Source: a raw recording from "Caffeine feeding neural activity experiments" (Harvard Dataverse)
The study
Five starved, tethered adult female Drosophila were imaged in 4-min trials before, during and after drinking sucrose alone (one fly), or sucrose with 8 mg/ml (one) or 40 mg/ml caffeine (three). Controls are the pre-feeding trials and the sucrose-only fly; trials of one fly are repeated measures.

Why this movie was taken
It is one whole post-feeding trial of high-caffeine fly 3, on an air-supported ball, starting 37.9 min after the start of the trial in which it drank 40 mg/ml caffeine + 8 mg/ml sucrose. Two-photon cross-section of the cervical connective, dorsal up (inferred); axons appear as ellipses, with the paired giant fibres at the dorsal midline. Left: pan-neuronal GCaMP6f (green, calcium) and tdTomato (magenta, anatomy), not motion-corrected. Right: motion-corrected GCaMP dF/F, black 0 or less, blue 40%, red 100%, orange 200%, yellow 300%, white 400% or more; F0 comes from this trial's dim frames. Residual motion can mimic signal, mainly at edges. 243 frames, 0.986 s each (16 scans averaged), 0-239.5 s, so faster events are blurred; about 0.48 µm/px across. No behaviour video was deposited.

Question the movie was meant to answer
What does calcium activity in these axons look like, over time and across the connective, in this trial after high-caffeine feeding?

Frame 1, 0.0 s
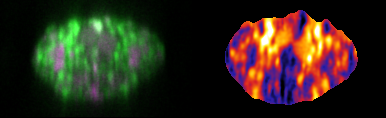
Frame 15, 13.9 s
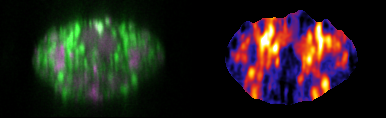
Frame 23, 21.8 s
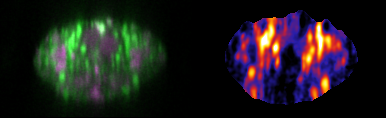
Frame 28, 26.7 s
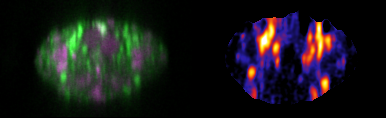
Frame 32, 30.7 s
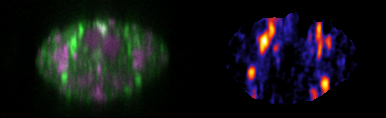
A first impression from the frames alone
Axon groups leave the opening state in a staggered, roughly bilateral order, and some rise while others fall. Seen in frames: giant fibres and many lateral axons sink first, some medial, dorsal and ventrolateral axons climb until about 14 s, dorsal axons hold and then drop at about 27-40 s, and a ventrolateral pair lasts to about 52 s. Established knowledge: as I recall, the source paper reports waves of connective activity after caffeine feeding, so a large event itself is probably not new. Its internal order may be. Inference: this could be the tail of such a wave with drive ending at different times. An alternative is one common decline seen through a saturating sensor, which would make the most loaded axons look as though they plateau and then collapse. The axons that still rise argue against that as the whole explanation.

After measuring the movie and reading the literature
Axon groups leave a calcium surge in turn
As one huge calcium surge in the neck axons of one caffeine-fed fly subsided, different axon spots went dark at different times (about 8 to 45 seconds into the recording) and three of 32 measured spots kept brightening while 17 were already dimming, but the left-right matching of this order is weak overall.

What could not be tested comes first. This movie begins after the event's onset, the preceding trial was not available, and 0 of 4 other movies contains a comparable event. Everything below rests on one decline in one fly. A blind test of left-right order came out largely against it.

The stagger is real. At the start about half the connective exceeds 100% dF/F; it drains over about 50 s. I decoded the colour panel and compared it with raw GCaMP registered on tdTomato. Lateral spots reach half at about 20 s on average, dorsomedial spots at about 29 s and a ventrolateral pair at 43-46 s. The order survives other thresholds and ring subtraction in dF/F (rho 0.97), but ring subtraction in raw green is much poorer (0.58).

Opposite trends are real but rare: in the first 14 s, 3 of 32 spots rise in both panels while 17 fall in both. The right ventrolateral spot rises only in dF/F. In-plane motion is an unlikely cause; slight focus change or indicator chemistry is not excluded.

Two parts of the first reading narrow. Bilateral order looked strong with 13 hand-made pairs, but automatic pairing on the tdTomato axis gives p=0.047 with 12 pairs and 0.41 without the ventrolateral and giant-fibre pairs; the result changes with the chosen axis. The giant fibres fall early, at about 16 s, but their traces are close to a scaled lateral mean, so I do not claim a separate schedule for them.

On cause, a shared decline seen through saturating sensors explains 97-98% of variance. It cannot produce rising axons with any monotone sensor, needs about 45-fold gain spread for the ventrolateral pair, and fits worse than own-offset, own-slope curves that use fewer parameters, although frames are not independent. I favour some axons recovering on their own schedule, exaggerated by saturation (55%), over saturation alone (35%). Whether drive ends or clearance differs is untested.

The source paper (PMC9411199) reports the waves and a reproducible order of activation in four regions, with giant fibres last and sustained, timed by peak. Its text does not give axon-level recovery times; its figures could not be viewed. Staggered exit of cell classes from runaway activity is known in seizures (PMC4124984). What remains new is small: the spread of recovery times, the late ventrolateral pair and the three contrary spots. The deciding test is this fly's preceding trial and the declines of other waves.

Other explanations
1. One shared decline through saturating sensors with per-axon gain, about 35% as the whole cause of the stagger. For: R2 0.974-0.983; peak dF/F predicts t50, rho 0.67. Against: 3 of 32 ROIs rise in both panels; the two longest-lasting ROIs are not the brightest; a model with fewer parameters fits better.
2. Motion, focus change or scattered light, about 5% for the main order, more for edges, the GFs and part of the rises. For: raw tissue drifts about 2 x 4 px over the same 30 s; GF traces resemble the lateral mean, and raw ring-subtracted GF times are unstable. Against: registered shift <=0.1 px, red texture correlation 0.989-0.993, riser centroids move about 1 px or less. Red is not a clean control in bright ROIs: about 15% of green appears in it.
3. Indicator photophysics: recovery of GCaMP from acid quenching while calcium is saturated could mimic the rises (5-10% for the rises; inference, untested).
4. Clearance or unbinding differing between axons rather than drive ending in sequence: compatible with broad lateral/GF and steep medial falls; not separable here and part of the preferred account.

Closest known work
PMC9411199 (opened) is nearest: same dataset and wave type, regional order of activation and GF persistence. Left as new: the spread of recovery times among axons, the late ventrolateral pair, and 3 of 32 spots rising while 17 fall.
PMC4124984 (opened): in human seizures fast-spiking inhibitory cells stop firing less than half-way through; same idea of classes leaving a runaway state at different times, other system, spikes.
PMC10809036 (opened passages): two-photon mouse seizures; cell-by-cell recruitment and terminal spreading waves, timed by onset.
PMC6424556 (opened passages): zebrafish PTZ seizures; onset lags, not offset.
PMC4749298 (opened passages): fly larval cord synchrony in seizure models; not termination.
PMC10076225 (opened passages): adult fly ascending neurons; no caffeine-wave discussion in the passages found.

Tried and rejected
One common linear exponential (R2 0.71). Section-wide bilateral order: hand pairing supported it, automatic pairing on the anatomical axis did not once the ventrolateral and GF-containing pairs were removed (p=0.41), so it was narrowed. A separate giant-fibre schedule: dropped, since the lateral mean reproduces it to 0.15-0.16 dF/F rms. Ring subtraction in raw green: only rho 0.58, unreliable. Late-trial rise as a second wave with the same order: rho -0.08 with t50, -0.23 with initial level. tdTomato as a clean motion control: green bleed-through. Outline ROIs 0, 1, 3, 6, 15 discounted for edge motion or panel disagreement. Ten searches found no report of offset order in such waves.
Could the processing have made it? One-second averaging cannot create differences of up to 30 s. The dF/F panel caps at 400%, hiding plateau changes in ROIs 2 and 10, and raw green is near its display limit there too (252 of 255). 3x3 binning and smoothing mix neighbours. The authors' motion correction can warp edges. F0 from dim frames rescales each pixel but cannot reorder its half-fall. The excerpt starts after the peak, so an early riser may still be in its onset.

